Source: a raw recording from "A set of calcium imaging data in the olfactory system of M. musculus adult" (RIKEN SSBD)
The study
Two-photon GCaMP imaging in living mice of sensory neurons, their axon terminals in olfactory bulb glomeruli, and mitral/tufted cells, comparing activity during nasal airflow and during odors at several dilutions.

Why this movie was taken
It is one trial of a concentration series with valeraldehyde, benzaldehyde and blank trials. The mouse is tracheotomized, with artificial sniffing (one cycle per 0.6 s, inferred). GCaMP3 reports calcium in mitral/tufted cells (dendrites in glomeruli, inferred). Odor: benzaldehyde 1:8100, inferred from the file label. No stimulus or sniff trace exists; odor onset is put at about 55 s by inference from other trials of the series, and offset is unknown. Both panels show the same 501 x 24 µm strip (0.66 µm per displayed pixel). Top: fluorescence, fixed contrast. Bottom: dF/F against the 48-53 s mean, blurred by 4 µm; black no change, red +30%, yellow +80%, white +150% or more, blue -25%, cyan -50%. There are 198 frames, 0.111 s apart, each the mean of 3 scans, covering 48.0-69.8 s of a 73 s recording. No motion or bleaching correction; detector offset not subtracted.

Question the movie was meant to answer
Does mitral/tufted cell fluorescence change during a trial with this odor dilution and, if so, where, when and in which direction?

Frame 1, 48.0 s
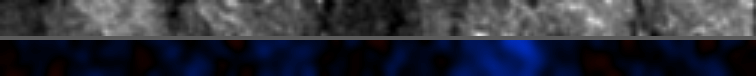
Mitral and tufted cells are the output neurons of the olfactory bulb. Each typically sends one apical dendrite into a single glomerulus, where it branches into a tuft and is excited by axons of sensory neurons sharing one odorant receptor. Periglomerular and short-axon cells hold that drive in check, so an odor can raise or lower output. GCaMP3 reports the resulting calcium, a slow readout of depolarization and spiking. With the trachea bypassed, artificial sniffing sets nasal airflow, which by itself can excite some sensory neurons mechanically. The trial asks what dilute benzaldehyde adds to, or subtracts from, this airflow-driven state.

The cells are now in their pre-odor state, about 7 s before the inferred onset. Mottled bright patches, probably dendritic tufts of several neighboring glomeruli, are separated by darker gaps that may be vessels or unlabelled tissue. Most lie close to their baseline mean, but one domain about 55 µm wide, just beyond the middle of the strip and near glomerular size, averages about 10% below its own, 15–18% at its lowest. Since that mean covers the next 5 s, its calcium should be higher at other moments of baseline. This suggests ongoing activity, perhaps sniff-coupled or spontaneous, though one frame cannot tell these apart or exclude slight tissue movement.

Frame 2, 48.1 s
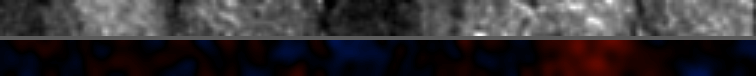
Calcium is rising quickly in two neighboring domains just beyond the middle of the strip, well before any odor is expected. The domain that sat about 10% below its mean is back at baseline after 0.11 s, while the bright patch beside it, also roughly glomerular in width, climbs from near baseline to about 7% above its own, 12% at its brightest spot. The rest of the strip stays close to baseline, so this is local rather than a shared change in brightness.

A rise this fast is near the limit of GCaMP3 at this frame interval and would fit a brief burst in tufts sharing sensory input. Because the two patches reach different levels, they are probably separate glomeruli driven with different strength or timing. Airflow is a plausible drive, as the interval spans about a sixth of a sniff cycle, but spontaneous activity would look the same. The strip shows almost no sideways shift, which makes lateral movement an unlikely cause, although a small change of focus cannot be excluded. Recurrence every 0.6 s would favor airflow, although a focus change locked to breathing or sniffing could also repeat.

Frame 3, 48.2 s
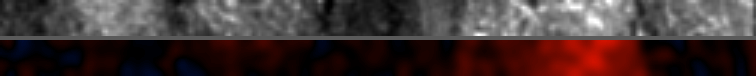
The calcium rise is building and now centers on one glomerulus-sized domain, about 60 µm wide, roughly three quarters of the way along the strip. It climbs in 0.11 s from about 7% to nearly 20% above its mean, with its brightest part at 27%. The neighbor that began below its mean now sits slightly above it, about 7%, so it is still rising, but less. Across the dark gap on the other side, tufts stay near baseline.

This border suggests that mitral/tufted dendrites in one glomerulus are driven together, probably by their shared sensory axons. Mutual excitation among sister cells could help, though slice recordings find no chemical synapses between tufted cells and strong inhibition from periglomerular cells instead [PMC8664379]. The weaker neighbor may receive less input or more inhibition. The rise is uneven within the domain, perhaps because some tufts respond more strongly.

Fine bright structures brighten almost in place, which weakens the movement explanation without excluding focus drift. Odor is still about 7 s away, so airflow or spontaneous firing remains the likely source.

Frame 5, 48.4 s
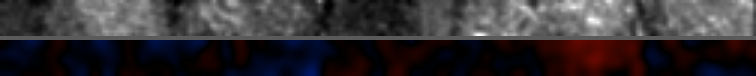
The airflow-driven or spontaneous calcium transient is already ending. In the strongly active glomerulus, mitral/tufted tufts peaked near 48.2 s at almost 20% above their mean, then fell to about 14% and now to 7%. The weaker neighbor held at 7–8% for one more frame before returning to baseline.

Firing has probably dropped as sensory input waned, perhaps helped by periglomerular inhibition, while pumps, buffers and diffusion clear the calcium. Losing more than half the signal in 0.2 s is compatible with GCaMP3, whose calcium release measured in vitro at 37 °C corresponds to a half-time near 0.13 s [PMC4630588]. The neighbor's full return within 0.11 s is faster than that, so either its calcium swings below the level averaged into its baseline or a small focus shift adds to the fall. Tufts elsewhere along the strip stay within a few percent of their means, and the bright structures stay in place, arguing against a shared shift.

Rise and fall both fit within one 0.6 s cycle; a new peak near 48.8 s would support sniff coupling.

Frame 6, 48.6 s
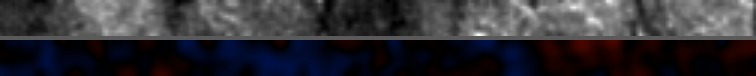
Calcium in the strongly active glomerulus is still clearing, and the transient is nearly over. Its tufts fall from about 7% to about 3% above their mean, with only patches of residual signal. The bright structures within it dim almost in place, so reduced firing and continued calcium removal probably explain most of the fall. The weaker neighbor slips about 2% below its mean, and about 5% near the shared border, so the two domains still sit at different levels.

This moment is about one sniff cycle after the first frame. The strong glomerulus is again close to baseline and the neighbor again low, though less than its earlier deficit of about 10%. That loosely fits airflow-driven cycling, but one rise and fall does not establish a rhythm.

Faint dips of about 3–4% across tufts in the first half of the strip, with slight rises at the far end, are near frame-to-frame noise and probably not separate responses.

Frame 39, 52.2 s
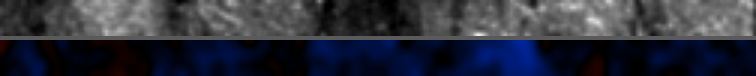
The weaker glomerulus just beyond the middle has settled into a steady, sniff-paced rhythm, which is the main activity before odor. Its mitral/tufted calcium peaked near 48.9, 49.4, 50.0, 50.7, 51.2 and 51.8 s and dipped between, swinging about 6% either side of its mean, so one cycle takes 0.6 s. Its present low, about 10% below the mean, is the latest trough. The swing is weaker in other domains and steps up and down at glomerular borders; the strong glomerulus beside it barely follows. Airflow-driven sensory input is therefore the likely pacemaker, as receptor types differ in mechanical sensitivity. Tufted cells may dominate it, since calcium imaging elsewhere found sniff-locking in 67.5% of tufted but 17.8% of mitral cells [PMC7378796]. The same rhythm appears in a blank trial, so it needs no odor. Sideways movement stays near 0.1 µm; a sniff-locked focus change is not excluded.

A second, unpaced event came near 50.0 s: the large first-half glomerulus rose to about 12% for two frames and recovered by 50.4 s. No other domain made a comparable jump, so mitral/tufted tufts of one glomerulus can burst together before odor, probably spontaneously.

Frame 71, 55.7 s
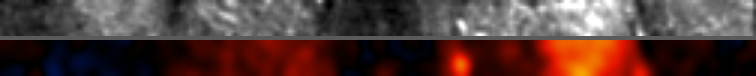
Mitral/tufted cells in a subset of glomeruli are now strongly excited, probably by benzaldehyde's first arrival, since the surge begins within about 0.4 s of the inferred onset. A compact structure about 10 µm long at the weaker glomerulus's outer edge, perhaps a tufted cell body or thick dendrite, brightened first, at 55.3 s, reaching 25%. Both neighboring glomeruli followed. The strong one averaged about 54% at 55.5 s, with its brightest tufts near 80%, and is now down to about 40%, still well beyond its 19% baseline transient. The weaker one averaged about 25% at 55.5 s and has fallen to 8%, which may be only the trough of its sniff cycle, while the compact structure stays high. In a trial with benzaldehyde at 1:100 the same edge structure and weaker glomerulus lead at the same moment, and in a blank trial the compact structure stays quiet, so odor is the likely cause.

The first-half glomerulus also rose, to about 21%, and is now declining; its timing fits odor, but it bursts to nearly this size without odor, so its case is weaker. Domains at both ends are still near baseline, which argues against a shared brightness change and suggests receptor-specific input.

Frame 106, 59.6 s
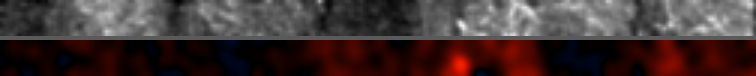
The odor response has split in time: one glomerulus answered mainly the first sniff, while its neighbor and the compact edge structure are driven again on each following cycle. Mitral/tufted tufts in the strong glomerulus fell from 54% to about 20% within half a second, held 15–17% through the next sniffs, and are near baseline after 58.5 s. Sensory adaptation or periglomerular inhibition could end their drive.

The weaker glomerulus instead peaked on later sniffs: about 36% at 56.1 s, then 32, 26, 18 and 14% at roughly 0.6 s intervals, settling to its pre-odor swing of about 10%. The compact structure reached about 57% at 56.1 and 56.5 s, ripples with each sniff, and still stands near 25%. Its ripples show renewed input rather than slow clearance alone. It stays in place beside tufts that do not shift, so movement does not explain it.

The domain at the far end also rose to about 15% from 56.0 s, pulsing with each sniff. It does the same in a blank trial, up to about 20%, so this part cannot be credited to benzaldehyde. The first-half glomerulus drifted a few percent below its mean, as in the blank, which gives no evidence of inhibition.

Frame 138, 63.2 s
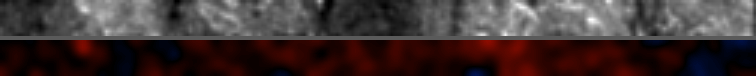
The odor-driven activity is over, and mitral/tufted cells are back in a state resembling the pre-odor one. The compact structure kept receiving sniff-paced input, peaking at about 25% at 60.3 s and 29% at 60.8 s together with a 17% pulse in the weaker glomerulus, then fell below 10% by 61.4 s. In benzaldehyde 1:100 and valeraldehyde trials of the same strip, responses also start falling near 61.3–61.5 s, so this probably marks the end of odor delivery rather than fatigue or a focus change. The strong glomerulus remains within about 10% of its mean, with no rebound or lasting suppression.

The weaker glomerulus keeps its 0.6 s rhythm, with troughs about 6–7% below its mean near 61.7, 62.4 and 62.9 s and a peak of 10% at 63.2 s, much as before odor. Airflow is therefore still driving it.

The dim domain beside it pulsed to about 14% near 62.6 s and fades over 0.5 s. It may be a weakly labelled glomerulus rather than an unlabelled gap, though its low signal makes it noisy. A small spot in the bright patch near the start of the strip has risen to about 10–15%; it may be a cell firing on its own, or tissue drifting into focus.

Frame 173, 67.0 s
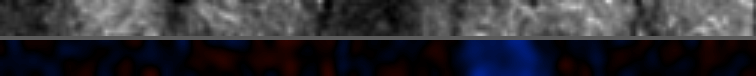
Mitral/tufted cells have returned to scattered single-glomerulus events on top of the sniff rhythm. The weaker glomerulus pulsed regularly, with peaks of about 10–15% at 63.9, 64.5, 65.0 and 65.6 s, then weakened to near its mean at 66.8 s. It is now falling again, to about 8% below its mean across a domain nearly 60 µm wide, with the strong glomerulus beside it at baseline. Its previous low was near 66.6 s and this fall may not have reached bottom, so the spacing still fits a 0.6 s cycle. A pause in airflow-driven input between sniffs, or periglomerular inhibition, could lower output here alone, and the single-glomerulus outline favors a neural cause.

Two other glomeruli were active separately. The first-half one brightened to about 10% near 64.7 s, with patches at 20%, and the strong one rose to 11% at 63.3 s and to about 15% at 65.7 s. These sizes match the transients seen before odor, so they are probably spontaneous or airflow-driven rather than delayed odor responses. The small spot near the start of the strip stayed up until about 65.5 s and then faded. No excitation like that of 55.5 s has returned.

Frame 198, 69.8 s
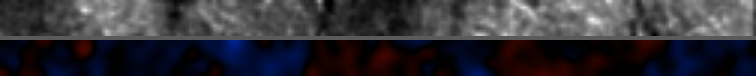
Mitral/tufted cells end the recording without another large excitation, while the weaker glomerulus keeps its sniff rhythm. Its troughs deepened to about 11–13% below the mean at 67.2 and 67.7 s, then its peaks recovered to 7% at 68.7 s and 9% at 69.3 s, one 0.6 s cycle apart, before the last dip and partial return. A slow change in cycle height on a steady period fits airflow drive whose strength, or whose background of inhibition, varies. The strong glomerulus rose to about 10% near 67.4 s and ends between slightly below and slightly above its mean, so the two still behave differently.

The small spot about 10 µm across, in the bright patch near the start of the strip, is back at roughly 10% after fading near 66 s. It may be a tufted cell or thick process firing on its own, or tissue moving in and out of focus; it does not follow the sniffs closely.

Overall, odor added a glomerulus-selective rise from 55.3 s: brief in the strong glomerulus, repeated on each sniff for several seconds in the weaker one, and lasting about 6 s in the compact edge structure, with no lasting suppression. A blank trial lacks these three responses, which supports benzaldehyde, though repeats at this dilution are still needed.

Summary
Mitral/tufted dendrites in each glomerulus receive receptor-specific sensory axons, while local interneurons limit their output; GCaMP3 reports the resulting calcium. Before 55 s, one glomerulus just beyond the middle, the weaker one, swung about 6% either side of its mean on every 0.6 s sniff cycle. Other glomeruli followed less or showed isolated transients: the strong neighbor rose almost 20% at 48.2 s and a first-half glomerulus 12% at 50.0 s.

From 55.3 s a subset became strongly excited, beginning with a compact structure at the weaker glomerulus's outer edge. The strong glomerulus averaged 54% at 55.5 s, about 80% at its brightest, fell to 20% within half a second and was near baseline after 58.5 s. The weaker one responded on successive sniffs, peaking at 36% at 56.1 s and fading by about 59 s. The compact structure reached about 57% (about 75% at its brightest), rippled with each sniff and stayed raised until about 61.4 s, so repeated drive fits better than slow clearance alone. Afterwards activity resembled baseline, with the sniff rhythm and occasional single-glomerulus transients of 10–15%.

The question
Yes, fluorescence changed, upward and selectively. The rise began at 55.3 s, within about 0.4 s of inferred odor onset. It involved the compact structure, the weaker and strong glomeruli and, less certainly, the first-half glomerulus, whose 21% rise at 55.5 s is no larger than a burst it makes in a blank trial. The blank trial shows no comparable change in the first three: the compact structure stays below about 13% and the strong glomerulus reaches 27% only late, near 60.7 s. Benzaldehyde at 1:100 excites the same structures, starting at the same moment. The far-end domain also rose to 15% from 56.0 s, but it rises to about 20% in the blank, so benzaldehyde need not be involved. The response ended when other odor trials begin to fall, near 61.3–61.5 s. I saw no lasting suppression: dips are troughs of the sniff rhythm, and the first-half glomerulus sits 2–3% low in the blank too. Attribution to benzaldehyde is well supported, but rests on one trial at this dilution, one blank and an inferred onset.

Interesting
1. Neighbors responded for different lengths of time: the strong glomerulus mainly on the first sniff, the weaker one for several sniffs and the compact structure for about 6 s. Adaptation or periglomerular inhibition may cut the first short. At 1:100 the strong glomerulus again drops early, after about 2 s, while others continue. I am confident of the difference, less of the cause or the cell type. In other work, tufted cells of one glomerulus also differ in latency and duration [PMC6597857]. Volumetric imaging with cell tracing and local GABA-receptor block would test this.

2. The weaker glomerulus follows every sniff without odor, in the blank as well as here, and its repeated dips are the troughs of that rhythm. Sharp glomerular borders and little sideways movement favor a neural, probably airflow-driven origin. After benzaldehyde at 1:100 the same tissue falls about 13% below baseline and loses the rhythm, which a movement artefact would not readily explain. Focus change is not measured directly. Stopping airflow, changing its rate and imaging a calcium-insensitive marker would settle it.

3. The far-end domain pulses with each sniff from about 56 to 61 s even in the blank. It is also the domain that valeraldehyde excites most readily, so a trace of odor left in the air line, or a change in airflow during the blank valve, could drive it. That is a guess; a photoionization trace and blanks run before any odor would tell.

